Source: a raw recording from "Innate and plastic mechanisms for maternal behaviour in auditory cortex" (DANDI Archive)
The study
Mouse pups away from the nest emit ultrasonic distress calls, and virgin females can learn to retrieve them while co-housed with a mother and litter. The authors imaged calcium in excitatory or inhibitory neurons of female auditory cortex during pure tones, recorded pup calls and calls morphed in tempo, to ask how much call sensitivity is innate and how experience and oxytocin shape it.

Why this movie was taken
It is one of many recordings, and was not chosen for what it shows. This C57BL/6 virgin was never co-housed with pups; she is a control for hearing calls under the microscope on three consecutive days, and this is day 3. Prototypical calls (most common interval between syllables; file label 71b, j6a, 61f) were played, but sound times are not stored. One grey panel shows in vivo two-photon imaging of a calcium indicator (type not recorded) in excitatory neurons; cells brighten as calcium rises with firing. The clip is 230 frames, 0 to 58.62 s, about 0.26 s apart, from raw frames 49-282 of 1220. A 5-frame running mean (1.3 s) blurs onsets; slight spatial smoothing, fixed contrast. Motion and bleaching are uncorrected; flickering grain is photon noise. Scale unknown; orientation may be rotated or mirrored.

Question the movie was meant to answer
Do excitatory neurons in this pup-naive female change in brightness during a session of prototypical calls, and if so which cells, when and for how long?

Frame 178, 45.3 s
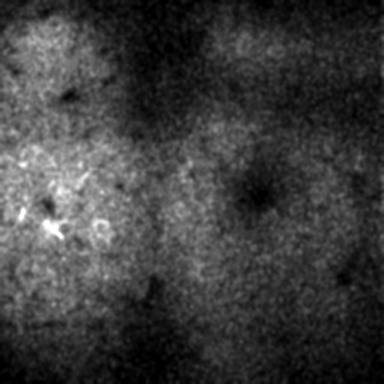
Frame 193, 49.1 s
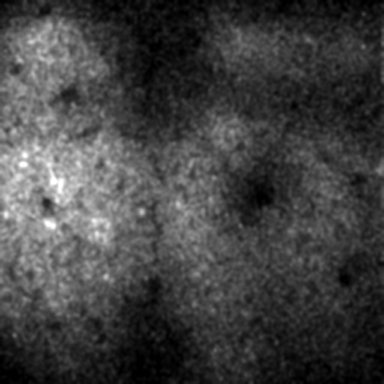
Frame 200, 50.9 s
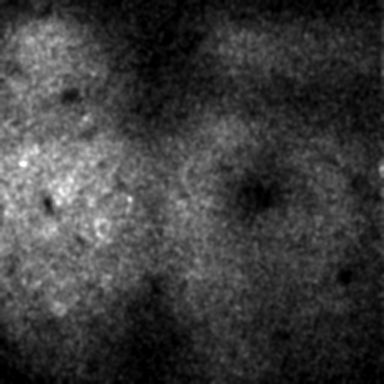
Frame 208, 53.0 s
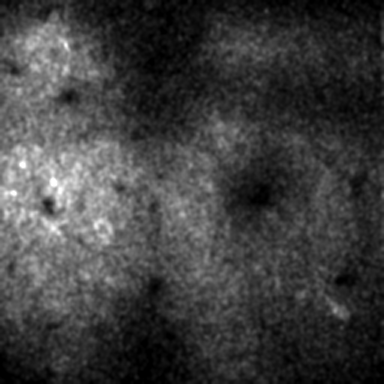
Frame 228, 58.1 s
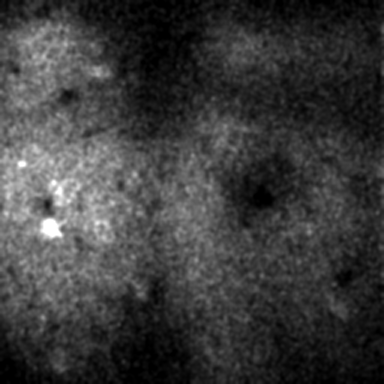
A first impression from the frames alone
A perivascular-looking stellate cell becomes the brightest object off the beat, with different brightness in what looks like the same plane. The cell is branched and bright at 45.1 to 46.8 s, faint at 48.4 s, and a saturated soma with several short processes at 56.8 s that is still bright at 58.6 s. A rod-like process and a slanted process flank it at both 45.3 and 56.8 s, which suggests similar depths, yet the soma is far brighter the second time. That favours a real rise in calcium. Its filled body, short radiating processes, position against a vessel-like hole and seconds-long signal off the shared beat fit a bursting neuron cut near its surface. They also fit a glial or other perivascular cell if expression is not strictly excitatory. Cell identity is a guess.

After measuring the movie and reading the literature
One auditory cortex cell flares between shared brightenings
In a mouse that never lived with pups, one branched cell beside a dark, vessel-like hole lit up strongly twice, about 11 seconds apart and out of step with the regular brightening of the whole field, most simply because it is an ordinary nerve cell that fired in bursts.

The claim kept is narrow: one cell flared strongly twice in this movie (2 of 2 large events exceed baseline) and once on day 2, and the flares are more likely real calcium than focus drift. Depth calibration, cell staining and sound times are missing, so mechanism and cell type are inferred.

A branched cell below a vessel-like hole is faint for 44 s, except during a tissue displacement at 5-6 s. It flares from 44.8 s, less strongly at 53.8 s, and from 55.6 s to the end. The flares reach 10-13 baseline standard deviations against a previous maximum of 3.3. The 5-frame mean blurs onsets but could not produce such flares.

The whole field brightens every 10.2 s, perhaps with the calls. The large flares start 5.4 and 5.9 s later, so 'off the beat' is right. That late window is bright in 3 of 5 cycles, strongly in 2, too few to separate spontaneous from late responses.

The first reader's key argument fails. Rod and slanted process are not independent depth marks: they rise with the soma. Regions chosen in the first flare recur in the second in 3 of 3 cases; no distant region does (0 of 6). Against a simple picture, only 4 of 14 segments of the second flare clearly appear in the first. The soma was also not 'far' brighter the second time: 1.5-fold in the mostly unclipped shell, 1.24-fold in the rod.

The conclusion survives on independent evidence. With the cell masked, background texture is normal in both flares, while the displacement lowers it from about 0.5 to 0.3. Earlier frames with the best-matching background show a dim soma for both flares (means 1.25-1.35, maximum 1.51), and the two flares resemble each other locally more than chance (0.588 against 0.470-0.544). Against it: local texture dips to the 5th percentile in the second flare, the displaced frames also brighten this spot, and small axial shifts (PMC7318612) were not calibrated. They may explain the extra segments and the late loss of branches.

Neuron over glia rests on the excitatory label and near-simultaneous rise; hippocampal astrocytes spread signals over seconds (PMC11089000).

A day earlier the same spot flares (2.09, z 9.8) with normal background.

The source paper could not be opened. The nearest paper opened, PMC6974354, already shows coupled soma-dendrite calcium events; nothing beyond another example is new. The lesson is to avoid depth marks that belong to the judged cell.

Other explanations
(a) A constantly bright cell drifting into plane: about 8% as the whole explanation. FOR: brightening in the 5 s displacement; PMC7318612 describes axial shifts of several microns that change intensity. AGAINST: normal background and small shift in 2 of 2 events and on day 2; background-matched earlier frames are dim for both. A partial contribution, notably to the outline at 57.4-58.6 s and to the extra segments, is not excluded.
(b) Astrocyte or other perivascular cell, with real calcium: about 11%. FOR: beside a vessel-like hole, stellate outline; no stain. AGAINST: excitatory label; soma and processes rise within about 0.3 s (blurred by a 1.3 s mean), while PMC11089000 reports spread from processes to soma over seconds, on average, in hippocampal astrocytes, with exceptions (other region).
(c) Dying or overfilled neuron: about 1%. AGAINST: falls to 1.28-1.5 between events at 50-53 s, and back to baseline on day 2.
(d) Sound-locked late response, whichever the cell type: untestable without sound times; the late-phase window is high in 3 of 5 cycles, 2 of 5 strongly.
The first reader's argument from rod and slanted process as depth marks fails: both brighten with the soma and behave as its own branches. The matched plane is supported instead by the independent background.

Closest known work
Nearest: PMC6974354 (passages opened): GCaMP6s in soma, trunk and tuft of layer 5 pyramidal cells, awake mouse V1, strongly coupled. Same: soma and dendrites rise together. Differs: V1 layer 5, apical tuft. Left as new here: only one more example, in auditory cortex of a pup-naive female.
PMC6968873 (passages opened): spontaneous GCaMP6s activity of the same auditory cortex cells over weeks. Same: ongoing activity of cells tracked across days. Differs: network analysis, not single events.
PMC7459331 (passages opened): sparse auditory cortex cells with high-rate bursts to trained sounds, largely absent in untrained mice. Differs: sound-locked and training-dependent; sound relation is unknown here.
PMC11089000 (passages opened): astrocyte signals spread from processes to soma over seconds. Differs in timing and region.
PMC7318612 (passages opened): axial motion as an intensity confound, corrected with a vessel reference volume. Same confound, no reference volume here.
PMC8387235 (passages opened): photometry and tetrode recordings in auditory cortex of co-housed virgins. No matching single-cell imaging in the passages read.

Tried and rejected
The first slanted-process region was misplaced and redrawn. Event 2's first matched-frame test included event-1 frames; it was rerun with frames up to 165 only. Branch regions in checks were drawn on the events themselves, which is circular; a check selects in one event and tests in the other. Null or contrary results: hand-drawn rod-soma bridge not significant in either event (z about 2); lower-right branch absent in event 1 (z 0.8); vertical process not above baseline maximum in event 2 (2.7 versus 3.8); 10 of 14 event-2 segments not clear in event 1. The survey of other movies returned 151-179 peaks each, mostly dim-edge noise, and was used only for its saturated entries.
PROCESSING: the 5-frame mean blurs onset by 1.3 s and can make separate rises look simultaneous; it cannot create flares lasting over 2 s with z about 10. Fixed contrast clips the peaks and exaggerates a 'saturated' look. The excerpt hides the decay and limits the count to two large events. There is no projection; a single optical plane makes depth ambiguous.

